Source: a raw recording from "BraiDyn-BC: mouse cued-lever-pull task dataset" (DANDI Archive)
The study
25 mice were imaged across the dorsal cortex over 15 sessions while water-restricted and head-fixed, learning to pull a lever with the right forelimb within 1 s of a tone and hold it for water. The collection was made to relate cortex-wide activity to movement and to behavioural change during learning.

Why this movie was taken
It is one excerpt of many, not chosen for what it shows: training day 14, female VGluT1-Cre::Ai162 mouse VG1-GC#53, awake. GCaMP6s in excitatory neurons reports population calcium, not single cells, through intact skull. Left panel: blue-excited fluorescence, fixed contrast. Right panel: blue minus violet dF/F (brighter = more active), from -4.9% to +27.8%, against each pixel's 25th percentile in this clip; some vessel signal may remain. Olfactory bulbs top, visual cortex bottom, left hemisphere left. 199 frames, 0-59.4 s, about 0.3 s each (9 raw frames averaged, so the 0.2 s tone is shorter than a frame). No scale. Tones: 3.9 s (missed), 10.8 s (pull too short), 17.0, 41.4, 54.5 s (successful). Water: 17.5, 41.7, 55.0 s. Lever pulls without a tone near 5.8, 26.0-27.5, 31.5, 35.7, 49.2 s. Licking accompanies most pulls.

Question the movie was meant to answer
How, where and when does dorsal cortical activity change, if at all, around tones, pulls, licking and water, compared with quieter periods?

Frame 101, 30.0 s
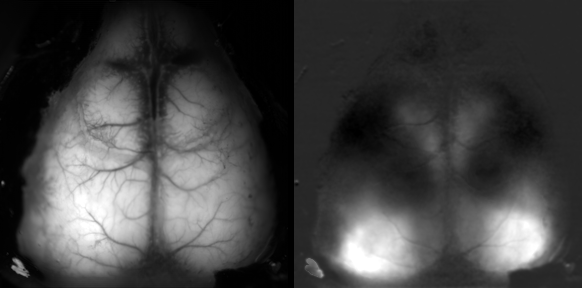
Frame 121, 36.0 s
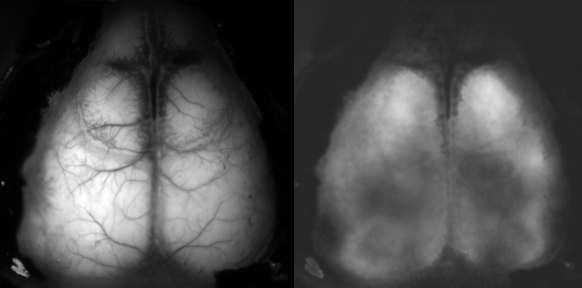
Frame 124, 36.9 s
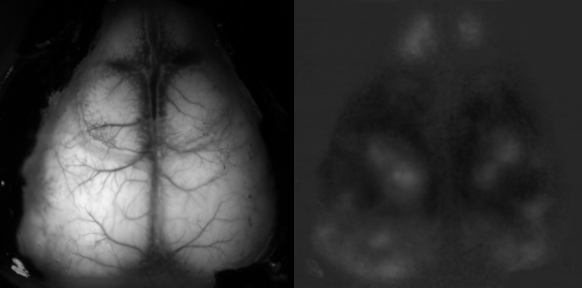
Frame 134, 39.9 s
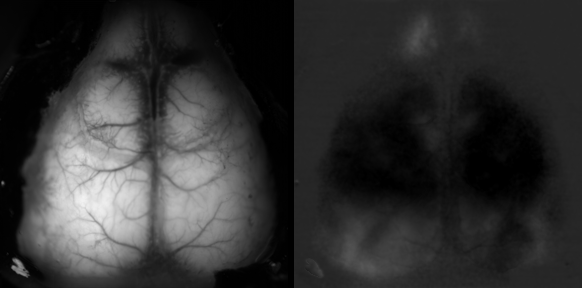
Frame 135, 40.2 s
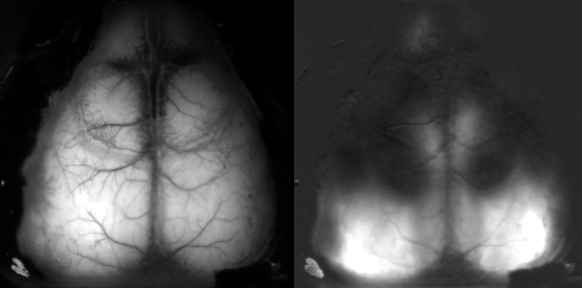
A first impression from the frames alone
Abrupt visual bursts at rest pass to midline and frontal cortex, while probable primary visual cortex empties first and leaves paired dark ovals. Seen: both visual cortices brighten within one 0.3 s frame (30.0, 35.4, 40.2, 58.8 s). Often one frame later, frontal and midline cortex are strong (30.3, 59.4 s). Sharply bounded posterior ovals then fall below their surround (39.0, 41.1, 59.4 s), while retrosplenial and probable higher visual cortex stay higher. At 35.4 s the left focus already has a dimmer centre and a bright rim. No task event is logged at these onsets. Inference: primary visual cortex may be shut off, by inhibition or loss of thalamic drive, after starting a sequence that higher and midline areas carry on. Saccade, blink or internally generated drive are alternatives. The order recurs but its cause is unknown.

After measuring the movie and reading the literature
Visual-cortex bursts at rest, then dark ovals
In one minute from one mouse both visual cortices flashed abruptly eight times, mostly while the body was still, and in five of seven measurable flashes they faded before the midline cortex; the dark ovals then seen are about as low as visual cortex is at other quiet times, so they do not show that it was actively shut off.

What could not be tested comes first. No eye, pupil, EEG or inhibitory-cell signal was available, so neither what triggers the bursts nor whether V1 is actively silenced can be decided. The ovals were matched to V1 by position, not by a retinotopic map.

The pattern is real. Eight abrupt bilateral bursts occur in this 60 s clip, with jumps of 9-26 percentage points of dF/F, two with weak foci 1-2 frames earlier. Retrosplenial cortex peaks after V1 in 5 of 8 and medial frontal cortex in 6 of 8; V1 fades before retrosplenial cortex in 5 of 7 measurable events. A frontal rise free of an adjacent pull or tone is left in 5 of 8. The order is not general: in four other task movies RSC follows V1 in only 12 of 32 detections. Nine raw frames were averaged per frame, so sub-0.3 s order is lost.

The paired ovals are fixed in place and present in raw blue. Clear ovals were seen in 3 of 4 other task movies. They do not by themselves mean shut-off. Zero is each pixel's 25th percentile in this excerpt, so V1's ordinary low level is drawn dark, next to neighbours still raised. Ovals were seen just before a burst (frames 116-117), and 3 of 7 episodes lack a burst in the preceding 2.5 s. Pooled over five task movies, V1 is lower after than before in 47% of 32 bursts, p=0.31.

Evidence against my reading must stand beside this. Within this movie V1 is lower after the burst in 5 of 7 complete events; raw blue is deeper after, around 30.0, 38.4 and 40.2 s; and clipping at -4.9% could hide undershoot. Blood is a possible reason for the blue dips but was not measured separately. A small V1 suppression is therefore not excluded.

Bursts favour stillness: 30 of 41 detections fall below the movie's median movement (p=0.0002, optimistic because events cluster and some are task-related). The one resting movie shows slower activity instead. I infer spontaneous network events of quiet wakefulness, at about 0.6. An ocular trigger is the main open alternative, despite darkness and sealed eye gaps.

The source passages read do not report this. The nearest opened paper, PMC9653484, describes occipital-retrosplenial activation across brain states; PMC4458613 gives the V1-then-RS-and-M2/AC order for visual stimuli. What is left as new is descriptive: V1 fading to its usual low level while its neighbours remain active.

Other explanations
1. Active silencing of V1 (first reader's mechanism), 0.15. For: V1 half-decays before RSC in 5 of 7; lower after than before in 5 of 7; deeper in raw blue. Against: pooled 47% of 32 lower; 3 of 7 low-gap episodes lack a recent burst. Needed test, not possible here: inhibitory-cell, voltage or spike recording.
2. Ocular or light trigger (blink, saccade, leaked excitation light), about 0.25, not exclusive with the network account. For: V1 then RS and M2/AC is the order of a visual response in PMC4458613. Against: task in darkness with eye gaps sealed by carbon-loaded cement. Needed test: eye video, not available here.
3. Haemodynamic or display effect as main cause of the ovals, 0.07. The percentile baseline and clip do make V1's ordinary low level look black, and the deeper raw-blue dips may be blood; no separate violet trace was available. Against: ovals are in raw blue with sharp borders.
4. Movement preparation, 0.07. For: 35.4 s is followed by a pull at 35.7 s; 40.2 and 54.3 s precede tones by 1.2 and 0.2 s. Against: 14.4, 30.0, 38.4, 51.3 s (4 of 8) have no pull within 1 s after. 58.8 s occurs while the lever is held. Bursts in other movies were not systematically aligned to task events.

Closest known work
Nearest, PMC9653484 (opened, keyword passages): wide-field GCaMP6s; joint visual-retrosplenial activation dominates REM, is PGO-like, and a REM-like pattern also appears in other states. Same areas; differs in sleep staging, and no V1-first fading or ovals in passages read.
PMC4458613 (opened, keyword passages): RS and M2/AC respond to gratings later than V1 (V1 vs M2/AC significant). Same order; differs in being stimulus-driven.
PMC12894671 (opened, keyword passages): awake voltage imaging; spontaneous and evoked 5-Hz bouts in V1; visually evoked bouts co-occur in RSC at about 18 ms lag (abstract extends this to spontaneous). Differs: oscillation with hyperpolarising phases that 0.3 s calcium frames cannot resolve.
PMC12871110 (opened, keyword passages): resting motifs with separate retrosplenial and visual bursts.
PMC3928052 (not available): title only.
Left as new: only the description, in this dataset, of V1 fading to its low level while RSC and higher visual cortex stay raised.

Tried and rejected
Rejected as main cause: repeated frames, image motion (max 0.28 px, though its four peaks are burst frames), violet subtraction as origin of the ovals. Not fully rejected: global light change (corners flat and debris follows V1 throughout, but dim pixels are damped), residual haemodynamics, and undershoot hidden by clipping. 'Ovals always need a burst' was rejected (3 of 7 episodes without one in 2.5 s; one viewed). In other2 the -5 gap criterion also catches frames where V1 is not low (e.g. frame 176, V1 13.1), so cross-movie gap counts are not used as oval counts. Searches on saccade/blink, low-arousal bursts and DMN anticorrelation found no closer match in titles and openings. Burst threshold and ROIs were hand-set.

